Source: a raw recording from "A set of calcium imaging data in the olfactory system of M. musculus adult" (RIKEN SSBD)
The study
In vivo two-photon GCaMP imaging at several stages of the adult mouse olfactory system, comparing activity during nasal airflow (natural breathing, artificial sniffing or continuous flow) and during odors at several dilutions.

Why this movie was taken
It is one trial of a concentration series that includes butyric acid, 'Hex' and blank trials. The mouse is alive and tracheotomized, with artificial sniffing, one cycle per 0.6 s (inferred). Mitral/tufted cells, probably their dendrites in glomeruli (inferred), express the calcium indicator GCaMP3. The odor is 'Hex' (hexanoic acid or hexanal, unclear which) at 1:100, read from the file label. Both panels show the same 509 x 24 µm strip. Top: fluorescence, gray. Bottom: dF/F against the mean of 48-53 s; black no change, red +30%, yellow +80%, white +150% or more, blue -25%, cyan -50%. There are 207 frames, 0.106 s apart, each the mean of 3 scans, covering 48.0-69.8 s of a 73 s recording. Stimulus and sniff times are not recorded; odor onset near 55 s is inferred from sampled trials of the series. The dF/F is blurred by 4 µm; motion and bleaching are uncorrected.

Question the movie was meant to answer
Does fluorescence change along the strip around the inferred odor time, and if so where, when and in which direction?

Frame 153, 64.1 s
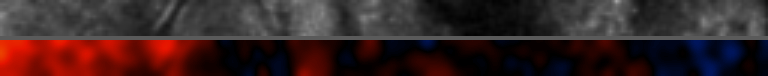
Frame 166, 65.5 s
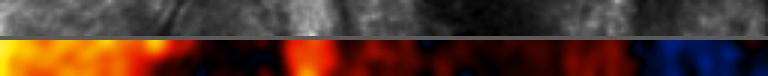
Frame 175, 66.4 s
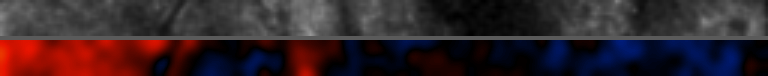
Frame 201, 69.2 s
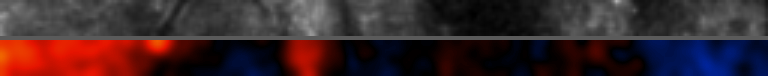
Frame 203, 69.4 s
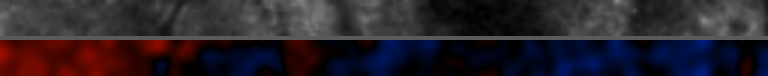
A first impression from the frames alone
The same two territories mount a second, ramping response after a silent dip. Seen: after the responders sit 4-10% below rest at about 62.2-63.3 s, near-end sniff peaks grow from about 13% to 34, 47 and 60% (65.5 s), hold, then wane to about 34% at 69.6 s; the band rises to about 40%. The first response neared its peak in a few tenths of a second; this one builds over several sniffs. The neuropil between the two, and the far end, do not join. Per the notes it is absent in the blank and at the two weaker Hex dilutions. Inference: sensory neurons blocked or adapted by strong odor could regain firing as concentration falls through their working range; alternatives are odor returning from tubing or nasal mucus, or a post-inhibitory circuit rebound.

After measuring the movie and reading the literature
Smell areas fire again after odor ends
In one mouse, a narrow patch of the olfactory bulb that responds to odor falls silent when the odor seems to end and fires again two to three seconds later in all three odor trials compared and this one, but not in the single blank trial; a second patch does so in two of the four, and leftover odor could be the cause.

Why the second response happens is untested: no odor monitor, sniff trace or sensory-neuron recording exists, and each condition is one trial in one mouse. What is seen is clear. Two patches that respond to odor, the near end and a narrow band, fall silent when the odor apparently ends (about 61.5 s, inferred from neighboring territories recovering) and then fire again, sniff by sniff.

At Hex 1:100 the near end dips to -4.4%, its swing per sniff falls from 8.2 to 1.8%, and it climbs over several sniffs to 58% peaks; the band reaches 38%. The mid neuropil and far end do not join. Over all five movies the band re-rises in 4 of 4 odor trials, the near end in 2 of 4, and neither in the one blank. The first reader's statement that it is absent at weaker Hex holds for the near end only.

The pictures are means of 3 scans, blurred by 4 um and uncorrected for motion. None of these would make a patch-specific, sniff-locked rise lasting seconds: image shift is sub-pixel and already present in the dip, and the gray panel agrees. Clipping at 150% hides the first peak but not the second.

On cause, the near end re-rises most after the strongest Hex although that odor drove it least by the end (17% against 99% at 1:8100), and the band's dip is deepest where its re-rise is smallest. Simple rebound from suppression fits poorly. The sniff phase of the second response lies between rest and odor in 3 of 4 band cases, and in butyric the near end's is that of a weak odor; one band case equals rest. That favors trace odor, about 45%. Against simple washout, the band's delay is 2.52, 2.35 and 2.21 s from strong to weak Hex: the predicted direction, but tiny for an 81-fold range. A neural aftereffect is about 25%. A valve leak or second delivery is also about 25%, since the blank itself shows responses at the inferred switching times. An optical artefact is about 5%. Hex dose falls with trial order, so dose and order are confounded. Surround inhibition, used in my first draft, proved uninformative and is withdrawn.

The source paper could not be found. The nearest work opened, PMC13066794, finds odor-active glomeruli suppressed afterwards while others become active. Silence then re-firing of the same patches was not found in a limited search. An odor monitor, axon imaging and randomized doses with varied duration would decide it.

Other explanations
1. Odor-dependent neural rebound or recovery with its own delay, amplifying the airflow response (about 25%). For: delay of 2.2-2.5 s in 3 Hex trials; band re-rises in 4 of 4 odor trials. Against: band dip is deepest (-14%) and re-rise smallest at 1:8100; near end re-rises in only 2 of 4; in-between sniff phases; butyric delay differs (3.17 s).

2. Second delivery, valve leak or flush near 63.5 s (about 25%). For: similar clock time in all odor trials; dose-ordered; a blank line would show nothing. Valve or flow effects are real here: the blank itself shows a band rise to 39% and inhB suppression from 55 to 61 s. Against: ramps over several sniffs; butyric half-rise is 0.7-0.8 s later than the two weaker Hex trials. Not excluded.

3. Motion, focus, bleaching, display or averaging (about 5%). Against: sub-pixel shift, patch-specific, sniff-locked, both panels, absent in blank.

4. Trial order: file numbers 29, 31, 33 run in falling Hex dose; fatigue over trials could mimic dose dependence. Cannot be separated here.

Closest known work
PMC13066794 (passages read), nearest: two-photon imaging of mitral/tufted dendrites in mouse glomeruli after odor offset. Same: odor-specific activity for seconds after offset, suppression of odor responders. Differs: afterwards mostly other glomeruli are active; here the same patches dip and re-fire. It leaves concentration scaling untested. What is left as new: dip then re-firing in the same patch, and its dose order, if odor was truly gone, which is not shown.
PMC3578271 (passages read): offset responses in juxtaglomerular neurons, latency following odor duration; cell bodies, no dip then return.
PMC6397952 (passages read): mitral/tufted cells signal concentration decrements within a sniff; no silent gap described in the passages read.
PMC9352350 (passages read): glomeruli responding at picomolar odor, eductors washed against adsorption; makes trace odor plausible.
PMC6045664 (passages read): nothing similar. Keyword queries without match: PMC4585128, PMC11908152, PMC7230403.
Patterson, Lagier and Carleton 2013 ('odor afterimage') is cited in PMC13066794; not found, not opened.

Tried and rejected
Motion: too small and already present in the dip. Event common to all trials: nothing at 63-65 s in the blank. Near-end map correlations: unusable, first response clipped at 150%; band maps correlate 0.90-0.97 in 4 of 4 odor trials. Fiber at x 150-178 excluded for sub-pixel shift. Far-end decline as trigger: coincident in butyric, but about 2 s too early in Hex 1:100.

Withdrawn from my first draft: lack of surround inhibition as evidence that odor is weaker than 1:8100. InhB is suppressed in the blank too (swing 14.8 to 8.9%), inhA is not suppressed by butyric, and at 1:8100 offset inhA is already back at +1% with the near end still at 23%, so its absence says little. Also withdrawn: a dose-invariant delay; I now give the small shift. Bootstrap intervals for half-rise resample columns only and ignore the 0.6 s sniff step. The near 1:8100 timing in a check is a default with no real rise.

